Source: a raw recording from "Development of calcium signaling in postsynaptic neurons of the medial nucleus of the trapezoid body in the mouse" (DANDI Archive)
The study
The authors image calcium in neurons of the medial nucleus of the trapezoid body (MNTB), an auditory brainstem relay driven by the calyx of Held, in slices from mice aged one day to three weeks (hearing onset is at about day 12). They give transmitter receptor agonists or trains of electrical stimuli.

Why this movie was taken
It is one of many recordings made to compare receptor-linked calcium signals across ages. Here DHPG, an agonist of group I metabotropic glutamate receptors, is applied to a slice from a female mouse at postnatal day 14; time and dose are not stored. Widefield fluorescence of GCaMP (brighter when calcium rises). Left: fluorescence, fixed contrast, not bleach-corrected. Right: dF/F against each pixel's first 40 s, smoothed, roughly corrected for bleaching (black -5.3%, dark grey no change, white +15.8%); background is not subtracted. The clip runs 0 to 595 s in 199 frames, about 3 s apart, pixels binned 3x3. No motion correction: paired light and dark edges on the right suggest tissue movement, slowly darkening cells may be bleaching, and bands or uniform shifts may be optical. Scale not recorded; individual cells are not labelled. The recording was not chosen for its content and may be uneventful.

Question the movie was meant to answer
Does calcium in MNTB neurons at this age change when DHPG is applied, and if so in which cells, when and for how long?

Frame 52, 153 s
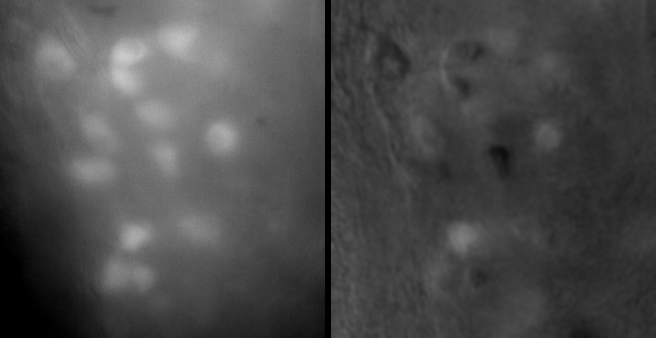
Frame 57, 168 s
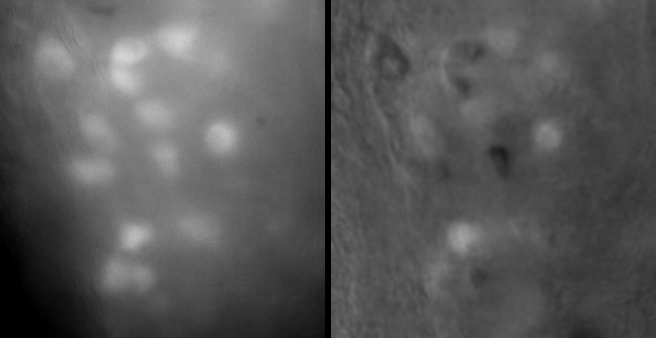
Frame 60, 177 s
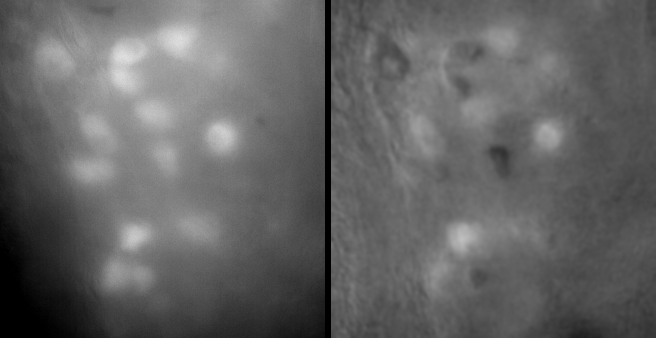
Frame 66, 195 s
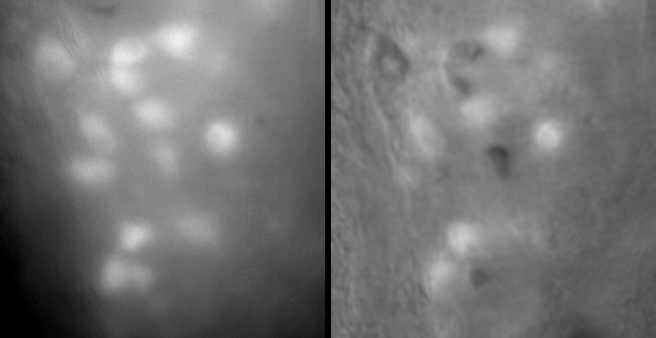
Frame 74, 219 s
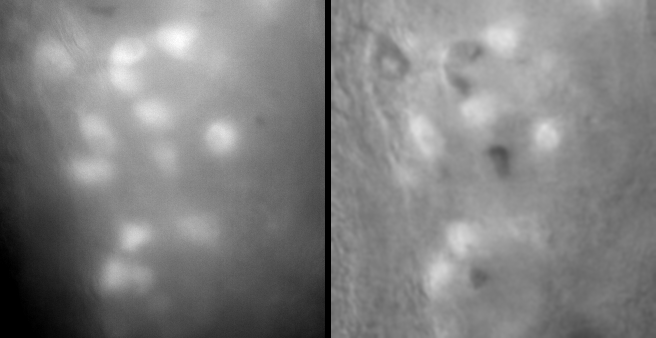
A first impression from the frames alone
Slow tissue-wide rise carried mainly by neuropil haze. Seen: the haze stops drifting down and turns upward at about 140-150 s, climbs about 11% by 252 s, and stays high to about 340 s before sinking. Known: group I mGluRs couple through Gq to IP3 and store release, and in other neurons to sustained entry. Inference: this is the best DHPG candidate at P14. A signal larger between cells than in some cells suggests dendrites, deep neurons, calyces or other labelled cells respond more than the in-focus somata. A slow change in light or an optical effect of solution exchange remains possible.

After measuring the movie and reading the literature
Slice-wide glow after DHPG, cause not settled
In a slice from a two-week-old mouse given a receptor-activating drug, the whole field brightens by about 11% and fades again, but calcium and stray or changing light cannot be told apart for this shared glow, while 7 of 13 chosen cells also brighten on their own at different times.

The deciding controls do not exist in this set: no vehicle run, drug log, antagonist run or calcium-insensitive channel. The cause of the shared rise is therefore inferred.

Group I metabotropic receptors release stored calcium, and the source paper reports DHPG responses of 9.3% at P7, 7.3% at P14 and 1.7% at P21. In this P14 movie the field fades, turns up at 141-153 s in 14 of 18 regions, gains 10.6% in cell-free tissue by 245-262 s, holds +9.6% at 290-335 s and returns at the end. Noise is 0.26%; brightness steps up to 1.4% sharpen the onset and peak. Drift and defocus cannot give a rise and return of the whole field.

Three of five other movies also rise, one weakly; P21 shows about +0.5% in the matching window, though it rises 3.9% elsewhere, and one movie is unreadable. Those repeats cut both ways. In the second P14 animal the rise and fall are equal in every brightness tenth, as added light would be, and at P7 the fall is greatest in dark tissue. In the main movie the rise instead grows with brightness, 584 to 1672, which fits labelled tissue but also a lamp gain. The paper's antagonist block favours receptors. I put calcium as the main source at about 55%.

The claim that haze carries most of the change holds as optics: soma discs hold 8.0% of it on 6.1% of the area, and surround change is 64-122% of soma change. Widefield projection itself mixes depths and could produce this, as shown for striatum and modelled for cortex. That neuropil responds more than somata is not shown.

Some somata add their own signal: 7 of 13 hand-picked cells beat all 150 control sites under three apertures and trend removal, peaking from about 186 to 429 s; the last, upper left, narrows and moves, leaving six firm. Against a general somatic excess, automatic picking finds a negative median excess in all five movies measured, and only 13 of 40 somata above surround in the second P14 animal. So the claim stays with this slice.

Binning 3x3 and 8-bit display (about 28 raw units per level) cannot create a rise of over 1200 units or cell excesses of hundreds; the bleach-corrected panel was used only to check gamma.

The nearest paper opened is the source, which already reports the DHPG response. What remains is a caution: raw ROI values include much shared light. Vehicle, antagonist and two-photon runs would decide.

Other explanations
1) Lamp change or optical effect of solution exchange supplies most of the common rise: about 35%. For: all measurements listed as AGAINST above. Against: similar onset in 4 movies, the paper's antagonist block, little matching rise at P21, brightness-dependent rise in the main movie (this excludes uniform added light here, not a gain change).
2) Neuropil truly responds more than somata: about 10-15%. For: in rec_16244311 only 13 of 40 somata exceed the surround in dF, and 10 of 40 in dF/F; in the main movie 6 of 12 auto-picked somata are not above it in dF/F. Against: 8 of 12 exceed it in dF; blur, fading and defocus give the same look; cells darker than haze lost contrast before the rise.
3) Labelled calyces: under 5%; the driver is GlyT2-Cre. Indirect action through calyx mGluR5 remains possible.
4) Autofluorescence or swelling: about 10% for part of the signal, untested.
5) Focus or drift alone: under 5% for the common rise; for cell responses about 15%. Enlarging the aperture keeps 7 of 13, and widths of the six tracked cells change by under 10%.

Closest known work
Nearest, opened: PMC13679670, the source paper: same DHPG response and age decline; it reports averaged raw cell ROIs. Left as new here: the measured share of surround light and the spread of surround-subtracted cell timing in one slice. PMC6338468 (opened in part): GCaMP in striatal cholinergic neurons, somatic signals ride on a synchronous surround signal from labelled processes; same optics, other nucleus, no DHPG. PMC7647397 (opened in part): model of widefield GCaMP sources, blur from deep tissue; cortex, no drug. PMC5823956 (FISSA, abstract only): surround contaminates somatic ROIs, with a correction. PMC3197673 (abstract only): DHPG mobilises calcium in dissociated hippocampal somata.

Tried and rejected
First gamma direction gave slope 0.52 and was replaced. Dark cells as proof that haze exceeds somata: rejected, their contrast falls before the rise. Sweep of solution: no consistent gradient. Lamp steps as a gain calibrator: intercepts unstable (1654-7156). Soma-excess timing in other movies: unreliable after automatic picking, and the script stopped at the P21 timing step. Low1, wedge and topL as firm responders: rejected or flagged. My earlier statement that repetition in other slices favours the drug was too strong: two of the repeats have an added-light pattern.

